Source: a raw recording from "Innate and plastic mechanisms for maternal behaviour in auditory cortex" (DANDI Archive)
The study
Mouse pups away from the nest emit ultrasonic distress calls, and virgin females can come to retrieve them while co-housed with a mother and litter. The authors imaged calcium in excitatory or inhibitory neurons of the auditory cortex of female mice while playing pure tones, recorded pup calls, or calls morphed to be faster or slower, asking how much sensitivity to calls is innate and how experience and oxytocin shape it.

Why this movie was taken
It is one of many recordings in the collection, which follows animals from before co-housing to after they begin retrieving. This is mouse NV41 (C57BL/6), a pup-naive virgin at baseline, imaged in vivo by two-photon microscopy while pure tones in half-octave steps were played. Sound times are not stored. The single grey panel shows a calcium indicator (type not recorded) in inhibitory neurons; a cell brightens as calcium rises with firing. The clip is an excerpt (raw frames 603-836 of 1450, about 3.9 frames per second), 0 to 58.62 s on its own clock. A 5-frame (1.3 s) running mean and slight smoothing blur fast changes; fine flicker is photon noise. Contrast is fixed; motion and bleaching are uncorrected. Scale unknown; the picture may be rotated or mirrored.

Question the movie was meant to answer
Do inhibitory neurons in a pup-naive female's auditory cortex change brightness while tones are played, and if so which cells and when?

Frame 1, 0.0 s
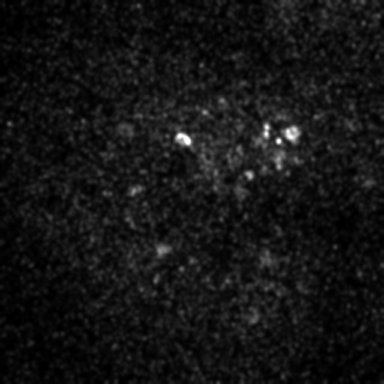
Inhibitory neurons of auditory cortex, a minority scattered among excitatory cells, take input from thalamus and from local and distant cortical axons and release GABA onto their neighbours, setting how strongly, how briefly and how selectively the circuit answers sound. When such a neuron fires, voltage-gated channels admit calcium, the indicator binds it and the cell brightens; the fall afterwards follows calcium clearance and indicator unbinding, typically over a second or so. Half-octave tones probe which cells respond in a female without pup experience, the baseline against which later co-housing can be compared.

At this moment only a few structures stand out from a dim background. One soma shows a bright crescent and another, some distance away, a ring around a darker centre, the pattern expected when indicator fills cytoplasm but stays out of the nucleus. Beside the ring cell lie a pair of bright spots and a single compact one, too small for whole somata at this plane; they are probably cut dendrites, tips of cells, or indicator or autofluorescent aggregates. Several fainter bodies are just visible. A single frame cannot separate firing from high resting calcium or heavy indicator expression, so brightness here does not yet mean activity; only changes from this level can show it.

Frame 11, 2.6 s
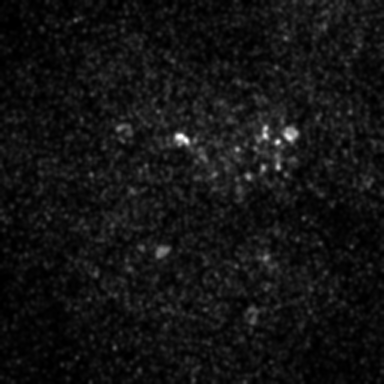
The ring-shaped neuron probably fired a brief burst. Its soma brightens within the first second, stays high until nearly 2 s, then falls back by 2.6 s, a time course that fits calcium entering with spikes and then being cleared. The crescent-shaped soma shows no comparable rise, so any activity was not shared by all labelled neurons. Without sound times, a tone response cannot be told from spontaneous firing.

Tissue movement is a serious rival. The bright structures shift slightly together, the compact spot beside the ring cell dims and recovers as that cell brightens, and a hazy body below narrows to a streak. Meanwhile the dim soma beyond the crescent cell resolves into a partial ring, and the lower soma becomes a sharper wedge. Such changes of outline suggest that breathing or movement of the brain carried different slices of these cells through focus, so the newly visible somata need not have fired, and part of the ring cell's transient may also be movement.

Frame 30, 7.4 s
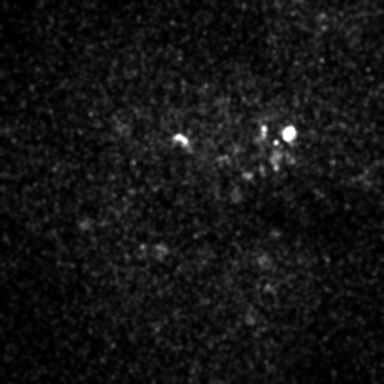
The ring cell fires again, this time more convincingly. Its calcium continues to decline after the earlier burst, leaving a dim ring from about 4 to 6 s; the soma then brightens slightly by 6.7 s and strongly by 7.4 s, above its earlier peak. The crescent soma and the paired spots nearby change little during that last rise, so a movement shared across the field does not easily explain it. Probably a volley of spikes opened calcium channels faster than pumps and buffers could clear the load, though the averaging hides the true onset. The dark centre disappears, probably because glow from cytoplasm around the nucleus swamps it at this brightness.

The other somata tell a different story. The partial ring beyond the crescent cell, the wedge and the lower soma all fade to haze over several seconds, while the hazy body below the ring cell broadens again. Such opposite, gradual changes fit slow drift in depth better than a coordinated fall in firing. Whether a tone drove the ring cell remains unknown.

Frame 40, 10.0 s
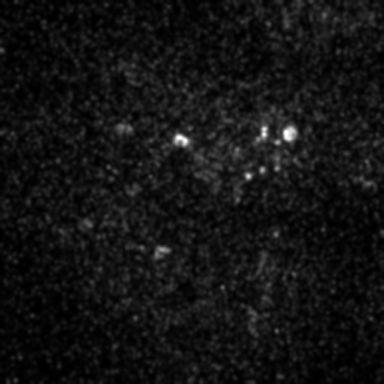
The ring cell's calcium stays high for more than a second before declining, so it probably kept firing rather than giving one brief volley. Its soma remains near the top of the fixed display range from 7.4 to about 8.7 s, where clipping could hide further rises, then dims from 9.2 s as clearance overtakes entry. By 10.0 s it is still well lit but uneven, its darker interior starting to show again.

The plane shifts during the same decline, so some of the dimming may be optical. The hazy body below the ring cell thins to a streak and the compact spot weakens, while the partial ring and the wedge return, much the arrangement seen at 2.6 s. The earlier "slow drift" is therefore better read as back-and-forth movement in depth. The crescent cell becomes an arch, and a thin process, probably a dendrite, appears beside it at 9.2–9.5 s and then vanishes, as expected when focus passes through it. None of these cells shows convincing firing.

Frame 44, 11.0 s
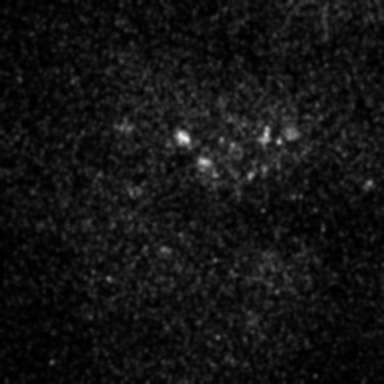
The ring cell's calcium falls toward rest while brain movement probably brings a different plane of cells into view. Its soma dims steadily from 10.0 s to a pale disc at 11.0 s, as expected when pumps, buffers and uptake into stores clear calcium faster than spikes admit it. Defocus probably steepens the drop, because the wedge-shaped soma and the small spots below the ring cell fade too.

A new body lights up next to the crescent cell, absent at 10.2 s, faint by 10.8 s and distinct at 11.0 s. It could be a neuron beginning to fire, but a faint ring-shaped soma nearby and a thin, dendrite-like process far from both also emerge, and the crescent cell fills out as the dark notch, probably its nucleus, leaves the plane. Those joint changes favour movement in depth; if the new body brightens further while its neighbours hold steady, firing becomes more likely.

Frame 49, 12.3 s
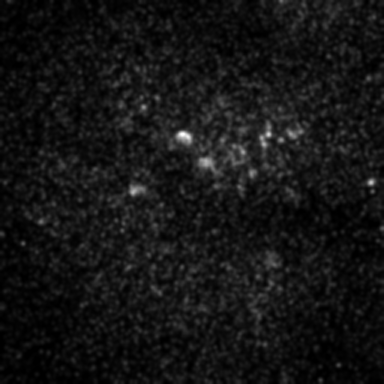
The brain probably makes a large excursion in depth here, so these seconds say little about firing. The tissue slides sideways, the lower soma vanishes by 11.5–12 s, the paired spots lose about two fifths of their brightness, and the partial ring beyond the crescent cell fades. At the same time the body beside the crescent cell, a soma on the side away from the ring cell and a patchy ring between the two groups all emerge. In awake mice the brain can shift by several microns relative to the plane of focus (PMC7318612), enough to exchange one set of profiles for another; whether this mouse moved is unknown.

The crescent cell's neighbour peaks at about 11.5–11.8 s and dims by 12.3 s, with a short process attached. Within such an exchange it is best explained as a neuron at another depth passing through focus. A calcium transient may be mixed in, but nothing separates it. The soma farther away is still brightening at 12.3 s, probably because it lies at a slightly different depth.

The ring cell cannot be read either. It had already lost about a third of its brightness by 10.0 s, which fits clearance, but its near disappearance by 11.8 s is largely loss of focus. It should not be taken as silent.

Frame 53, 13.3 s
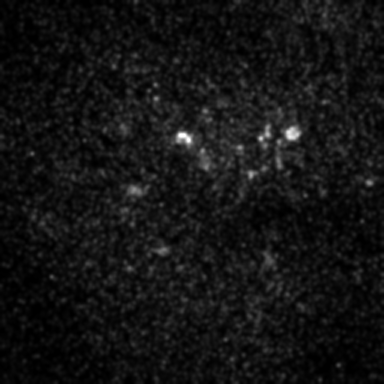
The ring cell comes back into view as the tissue returns toward its earlier depth. Its broken fragments at 12.3 s fill into a bright, mottled disc by 13.3 s. Over the same second the lower soma reappears, the crescent cell's neighbour fades to a hazy patch and the sideways displacement begins to reverse. Most of this rise is therefore probably refocusing.

The cell is nevertheless about as bright at 13.3 s as it was at 10.0 s, although the plane has not fully recovered. Calcium that had simply kept clearing since 10.0 s should have left a dimmer soma, so the ring cell probably fired again at some point during the excursion. When it did so cannot be told from these frames.

Other profiles remain in transit: the compact spot is weak, the body below the ring cell is a thin streak, the patchy ring between the groups is breaking up, and the soma beyond the crescent cell, on the side away from the ring cell, is still visible. The crescent cell keeps its bright arch without a clear transient.

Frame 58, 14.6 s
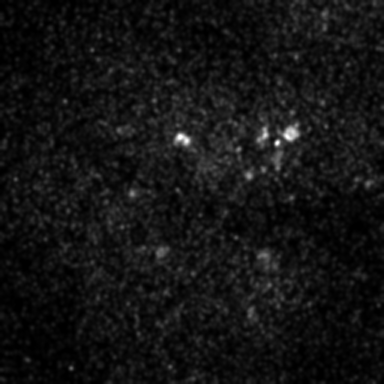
The ring cell carries raised calcium as the plane settles. Its soma peaks at about 13.8 s, above its level at 10.0 s before the excursion, then eases by 14.6 s to a bright rim around a darker centre. Because the cell returned brighter than it left, calcium probably entered again while it was out of view or just as it came back. The dark centre fits either some clearance, which would reduce the glow over the unlabelled nucleus, or a plane nearer the cell's middle.

The tissue is still completing its return. The compact spot beside the ring cell more than doubles in brightness, the streak below it blurs and broadens, the crescent cell's neighbour dissolves into haze, and the soma on the far side of the crescent cell shrinks to a small spot. All four changes continue the reversal of the excursion, so none needs a change in firing. The crescent cell shows no clear response.

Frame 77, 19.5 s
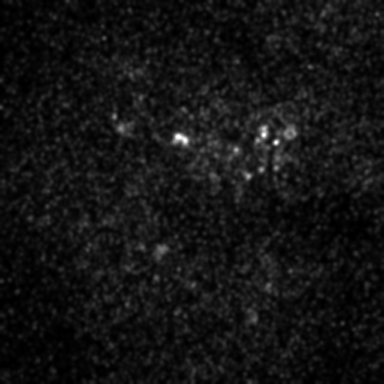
The ring cell's calcium stays raised for several seconds and then clears, so it probably kept firing. After the partial easing at 14.6 s its brightness holds until about 16.4 s, settles a little lower, and falls by nearly half between 18.2 and 19.5 s, leaving a pale ring around a dark nucleus. A single burst would be expected to decay throughout; the plateau suggests that calcium entry kept pace with clearance until the firing slowed.

The late fall is convincing because the tissue is comparatively still. The compact spot, paired spots and crescent cell hold their brightness, and the ring stays sharply outlined as it dims. Focus drifts a little: the paired spots sharpen, the streak below the ring cell breaks into spots, and the soma beyond the crescent cell reappears. No other soma shows a convincing transient.

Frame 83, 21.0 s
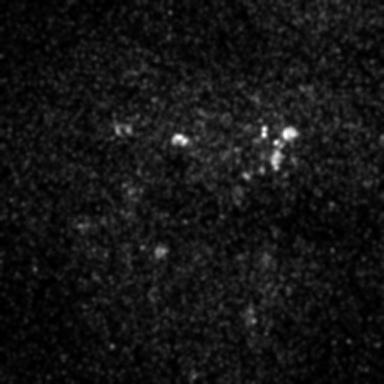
The ring cell begins a new burst, and the body below it probably fires too. From about 20.2 s both brighten steeply: by 21.0 s the ring cell has roughly doubled and the body has more than doubled to become a lumpy, elongated patch. This fits calcium entry outpacing clearance in both, with perinuclear glow hiding the ring cell's nucleus.

Movement does not easily explain the pair of rises. They are confined to these two structures, while the crescent cell, the lower soma and the spots beside them change only slightly, and the body brightens within an outline already faintly present at 20.0 s. The simplest reading is two neighbouring interneurons driven by shared input. The body could instead be labelled processes of the ring cell, since faint spots bridge the two.

The soma beyond the crescent cell becomes a two-pronged partial ring, so some change of plane continues. Nothing here shows whether a tone supplied the drive.

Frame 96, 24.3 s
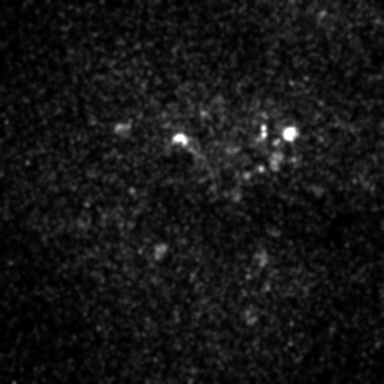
The ring cell holds its calcium high for more than three seconds, probably by repeated firing, while the body below it gives a much shorter event. The body peaks at about 21.5 s and loses more than half its brightness by 22.8 s, with the crescent cell and paired spots showing no matching loss. It probably received a brief drive and then cleared its calcium. The separate time course makes it unlikely to be simply part of the ring cell; a neighbouring interneuron is more likely.

The ring cell reaches the top of the display range by 22.0 s, dips and looks mottled with a small dark centre at 22.5–23.3 s, then refills by 23.8–24.3 s. The compact spot is also weak as the dip begins, but it is still bright at 23.8 s when the soma has already refilled. A second volley is therefore at least as likely as a plane passing near mid-nucleus. The body starts to brighten again from about 23.6 s.

The crescent cell brightens from about 24.1 s as a long, thin process, probably its dendrite, comes into view. This could be its first calcium rise, but the process has also appeared without any brightening of the soma, which favours refocusing.

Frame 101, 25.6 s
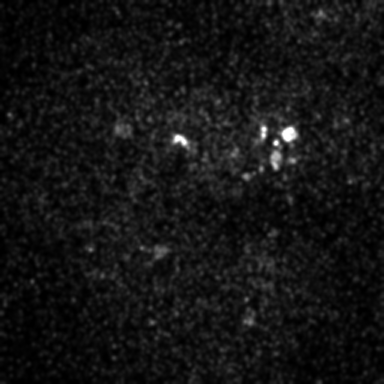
The ring cell still holds its calcium high, more than four seconds after this event began, so repeated firing probably continues. Its overall brightness hardly changes, although small dark patches reappear from 25.1 s; the patches therefore reflect the slice through the cell rather than a fall in calcium.

The crescent cell brightens by about a third to a peak near 25.1 s, then returns to its usual level by 25.6–25.9 s. Its thin process drops out from the far end toward the soma in the same half second. A brief burst filling soma and dendrite would look like this, but the paired spots far away fall by about a quarter at the same moment. One small change of plane, with a sloping dendrite leaving focus, explains all three more simply.

The body below the ring cell gains brightness again and tightens into an oval, staying bright at 25.6 s as the crescent cell and paired spots fade. Since it does not follow that change of plane, a second calcium rise in this neighbour is the likelier explanation, overlapping the ring cell's long event.

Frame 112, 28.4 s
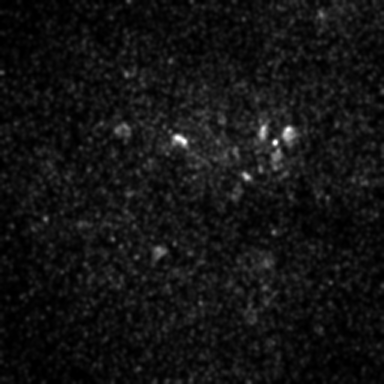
The ring cell's long event ends, after roughly seven seconds of high calcium that probably needed repeated firing. Its soma stays filled near the top of the display range until 27.4 s, turns mottled at 27.9 s and has lost about two fifths of its brightness by 28.4 s, with only one edge still bright. The tissue shifts little enough that clearance overtaking calcium entry is the best explanation.

The body below holds its second rise until about 26.9 s and starts to fall just before the ring cell does. The fall fits calcium clearance in both, and the near coincidence suggests that a drive they partly share was withdrawn.

Focus still drifts. The paired spots merge into one elongated shape, the soma beyond the crescent cell regains its partial ring, and the lower soma sharpens into a wedge. A small spot between the two groups brightens into a short rod from 27.9 s; calcium in a process is possible, but its new outline favours refocusing. The crescent cell stays bright without a clear transient.

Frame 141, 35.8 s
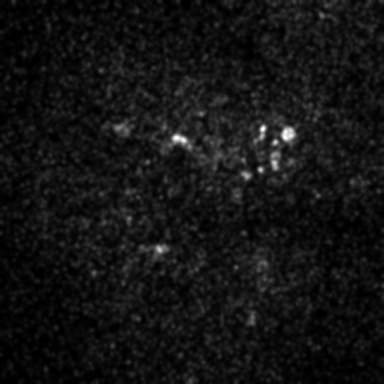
The ring cell returns to rest and then starts another event in two stages. It is at its dimmest near 30 s and a thin, dark-centred ring at 31.0 s, confirming that clearance ended the previous event. Its rim creeps up in patches to a modest level by about 32.5 s and stays there, as if the cell fired sparsely. From 34.3 s it nearly doubles in little more than a second, reaching a strong, mottled disc by 35.6–35.8 s, so a volley of spikes probably followed the slow build-up. The crescent cell and paired spots show no matching rise, which favours calcium over movement.

The body below starts to brighten about a second after the ring cell's steep rise, from about 35.5 s. At 20–21 s the two rose almost together, so if they share input, the delay between them varies. Its outline changes from a streak to a lump, so a small change of depth may contribute. A faint ring-shaped soma appearing briefly at 34.6 s is probably focus.

The steep rise comes about 14 s after the last one began. Without sound times, that spacing neither establishes nor excludes tone responses.

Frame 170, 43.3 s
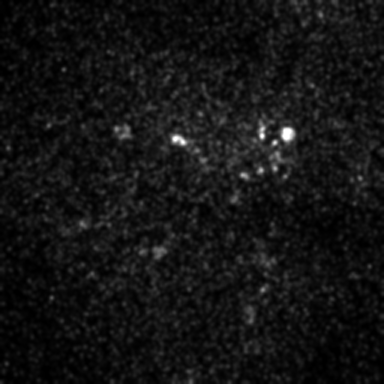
The ring cell sustains its event for more than seven seconds, the longest so far, with dips that suggest several volleys rather than even firing. It sags to about three quarters of its 35.6 s level by 36.6 s, climbs to the top of the display range by 38.4–39.4 s, becomes mottled at 42.0–42.2 s and is solid again by 43.3 s. Calcium entry probably outpaced clearance again after each sag, although a small change of plane may add to the mottling.

The body below peaks at about 36.6 s, just as the ring cell sags, then loses two fifths of its brightness by 37.6 s as the ring cell climbs. The opposed changes are confined to these two structures, so movement of the whole field does not explain them. They strengthen the case that the body is a separate interneuron. Its early, brief activity followed by the ring cell's long one is the order also seen after 21.5 s. Inhibition between them could produce the opposition, but so could different inputs.

The crescent cell stays bright without a clear transient; its arch fills out briefly at 39.4 s as the soma beyond it also brightens, which suggests depth movement.

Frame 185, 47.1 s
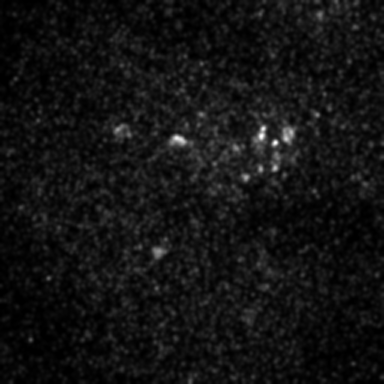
The ring cell's long event ends as calcium clearance overtakes entry, probably because its firing stopped or slowed sharply. Its soma stays filled until about 44.8 s, then halves in brightness in little more than a second and is a dark-centred ring by 46.6 s. At 47.1 s the rim is patchy and slightly brighter, too little to call a new rise.

Defocus does not account for the fall. While the soma is still bright at 44.5 s the compact spot has nearly vanished, and as the soma dims the compact spot returns and the paired spots brighten by about a quarter. Nearby structures are thus coming into better focus as the ring cell darkens, so the loss is probably a real calcium fall.

The paired spots fuse and the lower soma becomes a wedge, as when the previous long event ended. The paired spots also fused while the ring cell was brightening at about 7 s, so this tissue position does not belong specifically to event endings. The body below stays at a modest level, and the crescent cell shows no clear transient.

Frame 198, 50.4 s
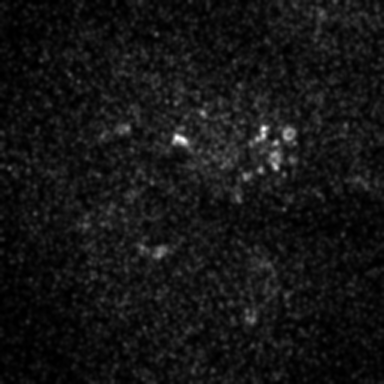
The body below the ring cell begins a rise of its own while the ring cell stays near rest. A faint, dark-centred outline at 49.7–49.9 s doubles in brightness and fills by 50.4 s. The ring cell is meanwhile a sharp, dim, dark-centred ring, and the crescent cell and lower soma hold steady. Calcium entering a second interneuron, with glow from its cytoplasm beginning to hide its nucleus, fits this better than a change of plane. The paired spots change shape and the compact spot weakens, so a small shift is also under way.

The ring cell's own event in this interval is slight. It flickers at a low level to about 48.6 s, brightens by about a third by 49.4 s without losing its ring shape, and is back to its low level by 50.4 s. That is about half the level of its strong events. A few spikes could cause it, since neighbouring structures do not brighten with it, but so small a rise is only a possible event.

The body's rise during the ring cell's decline argues against strict synchrony between them. The crescent cell's slight brightening near 48.6 s comes with a changed outline, so it is not convincing activity.

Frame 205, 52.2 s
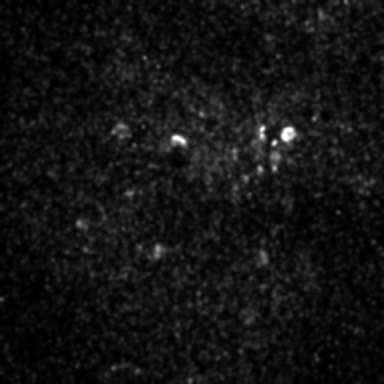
The ring cell begins a strong event about a second after its neighbour below. The body below peaks at 51.2 s, at nearly three times its earlier level, and has faded most of the way by 52.2 s. The ring cell remains a dim ring to 50.7 s, brightens from 50.9 s and more than doubles to a bright disc with a small dark centre by 52.2 s. Renewed spiking probably admitted calcium faster than the ring cell could clear it, while the body's firing had already ended.

Movement is not a strong rival. The handover is confined to these two structures, while the crescent cell and lower soma hold steady. The ring cell was sharply in focus when dim, so its low calcium beforehand was real. The compact spot sharpens and the partial ring beyond the crescent cell returns, so a slight change of plane accompanies the event without explaining it.

The body leads here, whereas near 35 s the ring cell rose first. Different inputs could reach the two cells at varying delays. Inhibition between them is possible, but nothing in the movie tests it.

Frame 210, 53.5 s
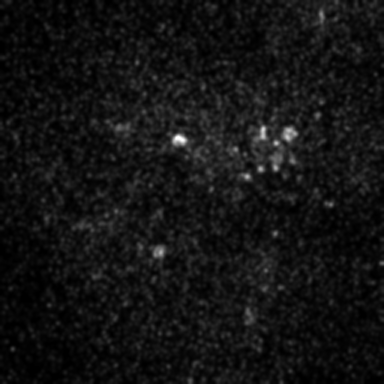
The ring cell's rise is already ending, after about two seconds of high calcium, which suggests a short burst rather than the prolonged firing of the two long events. Its soma holds near its peak to 52.7 s, then loses more than two fifths of that brightness by 53.5 s, leaving a mottled, mid-grey disc not far above its resting ring. Clearance overtaking calcium entry would produce this.

Movement contributes only modestly. The paired spots dim by about a tenth and fuse into a rod, the compact spot weakens slightly, the partial ring beyond the crescent cell fades and the lower soma rounds up. The crescent cell holds its brightness, and the drop in the ring cell is several times larger than any of these changes. Because the paired spots have fused during rises as well as falls, their fusion does not by itself make the calcium drop doubtful.

The crescent cell thickens without a clear transient. The body below has settled to a hazy, dim oval, so both neighbours are falling quiet together.

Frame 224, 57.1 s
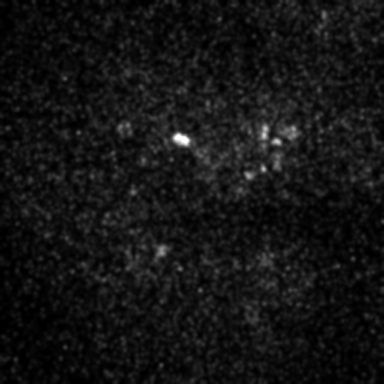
The ring cell probably fires another strong, short burst. Its soma brightens slightly by 54.0 s and reaches a solid, near-saturated disc by 54.8 s. It begins to shrink at 55.5–55.8 s, is a dim disc by 56.6 s and only a pale, patchy ring at 57.1 s. That course fits a volley of spikes admitting calcium quickly, then clearance once firing stops. Because calcium had come most of the way down by 53.5 s, this is better counted as a new burst, about two seconds after the last.

The fall has two parts. Down to about 56.1 s nothing else changes much, so that drop is probably clearance. After that the tissue shifts: it slides sideways, the crescent cell brightens by about a fifth and becomes two-lobed, and a faint process trails from it. Some of the ring cell's last dimming may therefore be optical, and the crescent cell's rise is better explained by refocusing than firing.

The body below rises only slightly around 54.8–55.3 s, as a streak. If the two cells share a drive, it barely reached the body this time.

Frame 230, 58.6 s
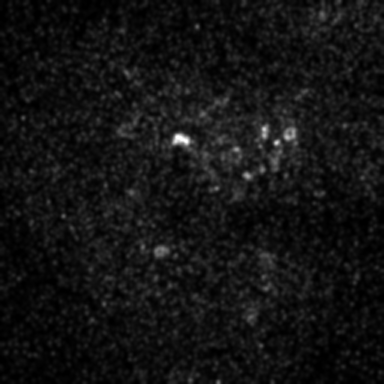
The ring cell has probably stopped its strong firing, its calcium now near rest. Its pale, patchy soma becomes a thin, dark-centred ring by 58.6 s. The rim is slightly brighter, but the sharper outline suggests refocusing near mid-nucleus rather than a new burst. Because the cell is in focus and still dim, its calcium must really have fallen since 55 s.

The plane still shifts. A dendrite-like process trailing from the crescent cell grows clearer to about 58.1 s, then fades as the soma returns to an arch. The lower soma turns from a wedge into a rounded ring, so its earlier wedge was probably an off-centre slice. A faint ring-shaped soma appears between the two groups, where the patchy ring emerged during the excursion at 11–13 s. The crescent cell's greater brightness here goes with this change of plane.

Across the excerpt, two neighbouring structures show convincing transients: the ring cell, with events of irregular length, and the body below it, probably a second interneuron, with briefer ones. Their activity overlaps loosely but is not locked. The crescent cell's neighbour appeared only during a depth excursion and is not evidence of firing. Without sound times, no event can be assigned to a tone.

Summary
Auditory-cortex inhibitory neurons receive thalamic and cortical input and release GABA onto neighbours, shaping how strongly and selectively the circuit answers sound. Their spikes admit calcium, which brightens the indicator until pumps and buffers clear it.

In this pup-naive female, one interneuron, the ring cell, dominated the visible activity. After a weaker burst before 2.6 s, its calcium was high at about 7–10 s, 13–18 s (onset hidden by movement), 21–28 s and, after a slow build-up, 35–45 s. Short, strong rises peaked near 52.5 and 55 s, with a slight one near 49 s. The long plateaus probably required repeated firing. Between events the soma returned to a dim ring around an unlabelled nucleus, as at 58.6 s.

The body below it, probably a second interneuron, gave briefer rises peaking near 21.5, 36.6 and 51.2 s, with another at 25–27 s. The crescent cell stayed bright without a convincing transient. A large excursion in depth at about 10.5–14 s replaced one set of profiles with another; smaller shifts continued throughout.

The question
The movie answers partly. At least one inhibitory neuron, and probably two, changed brightness during the tone session. The ring cell's clearest evidence is its sharp, dim ring at 50.4 s, its bright disc by 52.2 s, its near-saturated disc at 54.8 s and its sharp, dim ring at 58.6 s: the cell is in focus when dim, so its calcium really differs. The body's clearest rises, at 20–21.5 s and 50–51 s, were confined to it and the ring cell while other structures held steady. The crescent cell's neighbour, visible at 11–13 s, is not a credible responder, because it appeared as the lower soma vanished and the tissue slid sideways. Whether tones caused any event is unanswered, because sound times are missing.

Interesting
First, the ring cell's events ranged from about two to about ten seconds. Sustained drive or a state-dependent firing mode could explain this. I am fairly confident the durations differ, but not why. Fluorescence can follow the pattern of interneuron firing without giving its absolute rate, as shown for one indicator in slices (PMC6462485), so motion-corrected, unaveraged imaging with sound times, then targeted electrical recording, would test it.

Second, the body's three largest peaks fell about 15 s apart, and the ring cell was active around each, sometimes rising first, sometimes later. A recurring sound, shared arousal or chance could explain this; three peaks are too few to decide. Confidence is moderate that the two cells overlap and low that anything paces them. Sound times and the rest of the recording would show whether the spacing persists.

Third, the crescent cell stayed bright without clear transients. Steady firing, heavy expression, poor health or display saturation could explain it. Its two brightenings, near 25 and 57 s, came with changes of plane. The persistence is clear, its cause uncertain. Raw intensities, targeted recording and a calcium-independent fluorophore to track depth would help.

